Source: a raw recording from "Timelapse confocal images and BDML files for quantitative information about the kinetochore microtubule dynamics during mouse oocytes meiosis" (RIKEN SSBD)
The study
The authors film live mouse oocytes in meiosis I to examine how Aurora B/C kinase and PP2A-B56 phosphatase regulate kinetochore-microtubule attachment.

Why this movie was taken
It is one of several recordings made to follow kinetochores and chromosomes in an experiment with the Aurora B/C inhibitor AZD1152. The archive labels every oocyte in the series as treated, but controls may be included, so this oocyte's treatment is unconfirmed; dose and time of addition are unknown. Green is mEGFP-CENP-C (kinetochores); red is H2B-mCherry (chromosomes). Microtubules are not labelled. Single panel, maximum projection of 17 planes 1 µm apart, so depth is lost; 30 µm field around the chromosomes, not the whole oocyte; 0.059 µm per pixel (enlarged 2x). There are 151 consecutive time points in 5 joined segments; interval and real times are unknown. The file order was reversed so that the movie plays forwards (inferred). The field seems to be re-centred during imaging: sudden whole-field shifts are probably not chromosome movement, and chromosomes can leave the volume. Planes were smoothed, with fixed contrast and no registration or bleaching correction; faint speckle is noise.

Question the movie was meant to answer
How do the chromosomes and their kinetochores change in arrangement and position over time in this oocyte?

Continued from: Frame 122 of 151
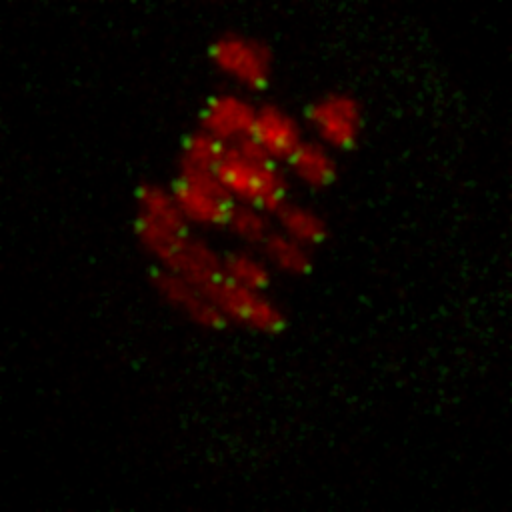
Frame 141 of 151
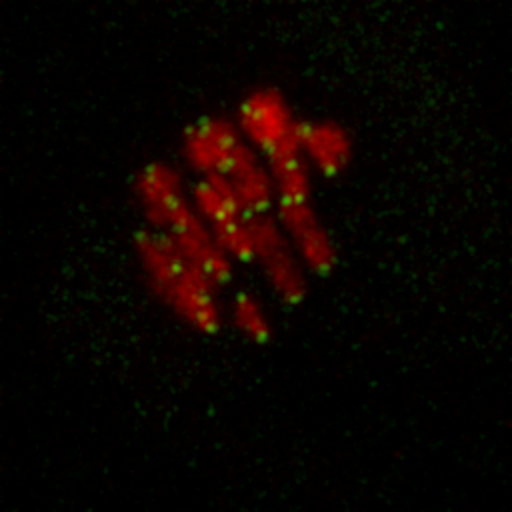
The spindle, still inferred, is holding its bivalents in balance without gathering them into a single plate, and it is turning as a unit. The bivalents' shared axis swings about 25°, more than half of it after frame 131. The whole band turns with them, so spindle or oocyte rotation fits better than separate reorientations.

Within the band, balance remains dynamic. Axial spread rises from about 13 µm to 17-18.5 µm at frames 129-132, then falls back to about 13 µm. The two isolated upper bivalents closed up by frame 125, parted again to about 5-6 µm by frame 128, then rejoined their neighbours by frames 135-138. At the other end a bivalent jutted outward at frames 128-131 and was later taken back in. These reversals suggest fluctuating opposing pulls on bivalents that are probably bioriented.

Bivalents now form parallel files, some apparently end to end, with several CENP-C foci across the middle. Two lower rods probably span about 4.5-5.5 µm, suggesting strong tension, though pairing is provisional. Homologs have not separated into two sets, so anaphase has not begun.

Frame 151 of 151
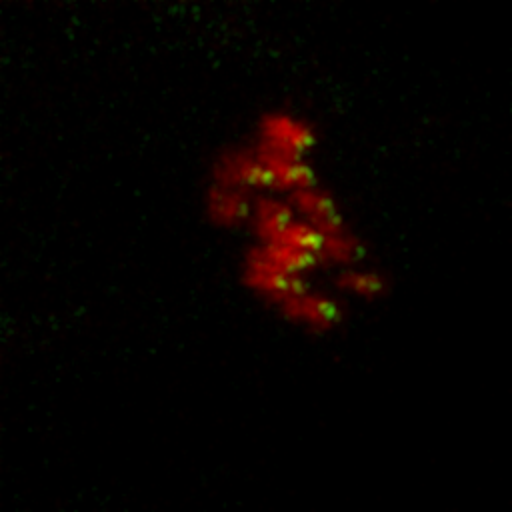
The oocyte has entered anaphase I: homologs are released and carried apart, although no tight plate ever formed. In other oocytes, APC/C activates separase, which cuts arm cohesin while shugoshin-PP2A protects cohesin near centromeres. The mixed band had lengthened from about 13 to 16 µm by frame 146 while still turning, then opened by frame 148 with CENP-C toward opposite outer ends. By frame 149 two groups were parting over at least 25 µm, with chromosomes strewn between them. Many lower ones carried two close foci at their leading end, probably sister kinetochores travelling together.

By frame 150 the homologs formed two sets with centres about 17 µm apart and CENP-C mostly leading outward. No H2B bridge joined them, though one chromosome still trailed its set. Their H2B signals were within about 15% of each other, compatible with an even split although one set was cut by the field edge.

Now one set has gathered into a compact, brighter group, with CENP-C mostly on one side and arms trailing, as expected near a pole. The other is out of view, so which goes to the polar body is unknown. About 20 CENP-C foci can be distinguished, but sister pairs and overlap prevent a chromosome count. The staggered departure probably reflects incomplete alignment at anaphase onset.

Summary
In meiosis I, a bivalent's two homologs must attach to opposite spindle poles, then separate when arm cohesion is lost. The movie runs from prophase-like chromatin (frame 1), through condensation (from about frames 6-7), to anaphase I (frames 148-151). Microtubules are unlabelled, so spindle behaviour is inferred.

By frame 23, kinetochores faced an open centre with chromosome arms outward, probably reflecting lateral contacts around a microtubule mass. Mouse oocytes are known to build a spherical spindle first, with chromosomes congressing over its surface toward a belt as it becomes bipolar [PMC12457643]. Twenty bivalents could be provisionally paired at frame 41. By frame 55 most had turned along a common axis, suggesting bipolarity. Individual kinetochore pairs then opened, sometimes abruptly (about 1 to 4 µm, frames 67-69), probably as opposing attachments formed, while other bivalents lost span or changed position.

Congression began by frame 84 (axial spread 18.5 µm), was partly reversed by frame 90 (24 µm), and produced a loose band about 13 µm long by frame 103. One late bivalent apparently crossed from one side of the band to the other at frames 100-104, then stretched and joined it by frame 113. The band persisted and rotated through frame 141, widening briefly around frames 129-132. Homologs then separated into two sets about 17 µm apart at frame 150, and one compact set remained in view at frame 151.

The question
The movie answers this partly. It clearly shows chromatin condensation, inward-facing kinetochores (frames 23-41), shared axial orientation (46-55), stretching and repositioning (59-71), a loose band (103-141) and homolog separation (148-150). CENP-C pairs generally changed from close together on one side to far apart at opposite ends, but unevenly and with reversals. Bivalents never formed a tight plate.

Projection, overlap and incomplete volume coverage make some pairings and spans uncertain. Attachment type and exact segregation balance remain unresolved, although the two sets carried similar H2B signal at frame 150. Treatment is unconfirmed and frame intervals are unknown. In other work, high AZD1152 causes misaligned chromosomes and failed cytokinesis [PMC3937256]. This oocyte instead stretches its bivalents and separates them cleanly, as do two sister recordings (120713_L5, L1). A third (120716_L9) keeps compact, poorly oriented bivalents until late and ends with chromatin drawn into a bridge. This oocyte therefore looks more like an untreated one, but that is a guess, and it cannot show what Aurora B/C inhibition does.

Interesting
1. One bivalent's H2B split at frames 70-71, with signal in the gap falling to about a tenth of the bodies' brightness, then recovered to about half by frames 73-75. It had also pinched and recovered at frames 63-67. Its homologs may share a thin elastic link. Confidence: moderate; tilt remains possible. Test: 3D super-resolution imaging of DNA and cohesin, with laser cutting of the link.

2. Stretch and position may be controlled separately. A stretched bivalent slid about 2 µm outward at frames 67-69, then 2-3 µm per frame back at frames 69-71, its span staying near 5-6 µm. A compact bivalent apparently travelled over 10 µm along the axis at frames 100-104 before it stretched. Confidence: moderate for the movements, low for the mechanism. Test: track kinetochores in 3D with labelled microtubules, then perturb chromokinesins or kinetochore fibres.

3. Anaphase began from a staggered band, with chromosomes strewn between the groups at frame 149. Two sister recordings also separate unevenly, though from somewhat tighter bands. The oocyte checkpoint is already known to respond weakly to a few misaligned chromosomes [PMC3898714], so a plate may not be required. Confidence: high for the staggered onset, low for the cause. Test: image Mad2 and securin with confirmed controls and inhibitor, then count chromosomes in the resulting eggs.

